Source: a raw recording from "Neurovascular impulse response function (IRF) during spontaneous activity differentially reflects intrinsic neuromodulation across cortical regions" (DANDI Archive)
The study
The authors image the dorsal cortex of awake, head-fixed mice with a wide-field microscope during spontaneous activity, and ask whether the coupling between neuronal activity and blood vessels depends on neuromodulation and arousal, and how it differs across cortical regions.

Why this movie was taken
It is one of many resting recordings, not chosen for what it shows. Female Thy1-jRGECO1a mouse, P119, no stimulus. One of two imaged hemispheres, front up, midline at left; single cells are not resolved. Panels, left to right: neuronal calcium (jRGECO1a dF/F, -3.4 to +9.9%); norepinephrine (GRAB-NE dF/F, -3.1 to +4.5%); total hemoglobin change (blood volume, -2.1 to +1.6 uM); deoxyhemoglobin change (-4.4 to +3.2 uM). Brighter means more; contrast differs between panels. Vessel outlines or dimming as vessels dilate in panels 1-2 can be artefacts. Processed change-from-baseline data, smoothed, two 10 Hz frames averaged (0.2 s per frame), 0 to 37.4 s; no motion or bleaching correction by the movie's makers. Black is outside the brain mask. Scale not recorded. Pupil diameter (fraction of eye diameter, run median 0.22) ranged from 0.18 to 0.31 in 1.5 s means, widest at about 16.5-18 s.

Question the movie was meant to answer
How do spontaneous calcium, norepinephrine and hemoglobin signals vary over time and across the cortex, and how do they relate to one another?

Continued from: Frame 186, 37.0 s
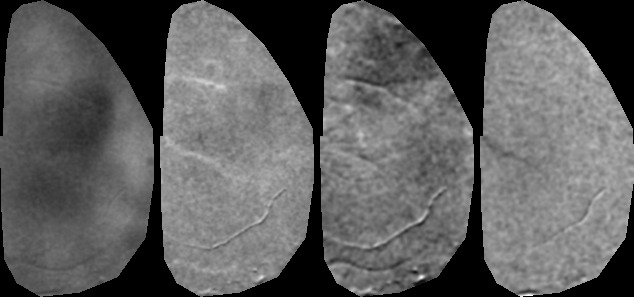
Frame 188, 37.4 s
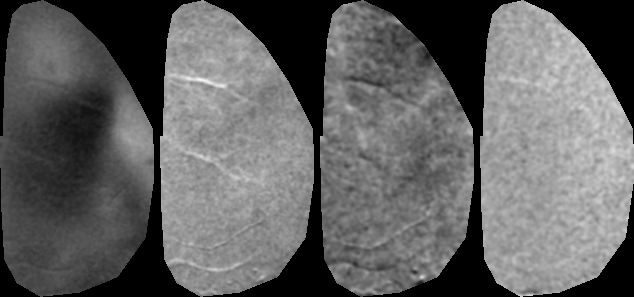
The cortex ends the recording in constriction, with neighbouring excitatory populations in opposite states. Lateral neurons, probably somatosensory or auditory, dim at 37.2 s, then fire again by 37.4 s, a flare sharply bordered by a central territory whose suppression deepens throughout. Surround inhibition or a central down state could explain the contrast; reduced blood volume cannot, because less absorption would raise the signal. No local hyperemia matches the flare, but the movie ends before one would be expected.

The last filled vessel over the medial patch fades as total hemoglobin stays low across most of the hemisphere. The mid-length transverse vein loses its washout between 37.0 and 37.4 s, and the anterior vein is slightly raised in deoxyhemoglobin by 37.4 s. This fits the oxygen-rich inflow ending, although the uniform background rise may be partly processing.

The two more anterior transverse veins stay brighter than their surroundings in GRAB-NE but dim slightly by 37.4 s as deoxyhemoglobin returns to them, so absorption explains that pattern better than norepinephrine release.

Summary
Excitatory neurons activate regionally, arterioles can dilate about a second later, and veins then carry away less deoxygenated blood. Slower or wider influences, including norepinephrine, act on the same vessels. Here medial-central neurons, probably limb sensorimotor, peaked at 1.8, 15.4-16.4 and 35.0 s, and branching vessels over them were fullest at about 3.4, 17.0 and 35.8 s. Anterolateral bursts at 28.0, 30.2 and 32.6-33.4 s gained their own hyperemia by 28.8, 31.4 and 34.2 s.

Superimposed on these local responses, blood volume fell and recovered across most of the hemisphere about every 3 s throughout the movie, with little matching rhythm in calcium. Deoxyhemoglobin followed inversely about 0.4 s later, implying changing inflow. GRAB-NE rose twice, at 4.2-5.8 and 14.8-16.2 s, each time as the pupil widened, and constriction spread outside the active region. The recording ended in constriction, with lateral neurons firing beside a suppressed centre.

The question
The movie answers this partly. Deoxyhemoglobin was the most uniform signal (97% of its variance shared across the hemisphere), calcium and GRAB-NE were intermediate (85% each), and blood volume was the most regional (66%). Once the shared component is removed, blood volume follows local calcium by 1.0-1.6 s in frontal, central, medial-central and anterolateral cortex (r 0.57-0.79), but hardly in lateral, posterolateral or posterior cortex (r below 0.3). Coupling also varied over time: the 10.6 and 20.2 s medial-central bursts had no clear hyperemia, and the 7.0 and 19.4 s refillings lacked a matching neuronal cause. GRAB-NE tracked the pupil (r about 0.7), together with it or leading it by up to 1.5 s, even after its hemoglobin-predicted part was removed. GRAB-NE and blood volume were opposite with no delay (r -0.67), also within single vessels; that is what absorption produces, whereas constriction should lag release. Adrenergic constriction is best supported at 14.8-16.2 s, when GRAB-NE exceeded that prediction. Other work likewise finds a global blood signal that correlates with the pupil (PMC4922613). One short recording in one mouse cannot establish arousal dependence or stable regional differences.

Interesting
1. Neighbouring excitatory populations took opposite states with sharp borders (33.4, 37.4 s), and lateral neurons fell below baseline after bursts (6.0-6.4, 24.6-25.2 s). This could reflect surround inhibition or local down states. I am fairly sure of the pattern, unsure of the cause. Record local field potentials and image or silence interneurons across the border.

2. Individual transverse veins seemed to report separate territories: the anterior vein lost deoxyhemoglobin with the anterolateral hyperemia (34.4-34.8 s) while the mid-length vein was still raised or near baseline, and the mid-length vein did so with the medial one (17.0-17.6, 35.6-37.0 s). I am moderately sure. Optogenetic activation of each territory, with vascular tracing and measurements of venous flow and oxygen, would test drainage.

3. The hemisphere-wide blood rhythm (strongest near 0.32 Hz, in both halves of the movie) is faster than vasomotion at about 0.1 Hz (PMC12096159). Deoxyhemoglobin also fell almost simultaneously with calcium across the hemisphere (r -0.77), too fast for washout alone. Blood pressure, respiration, movement or processing could explain these; I am unsure which. Record arterial pressure, respiration and locomotion, measure arteriole diameter by two-photon microscopy, and reprocess with motion correction.

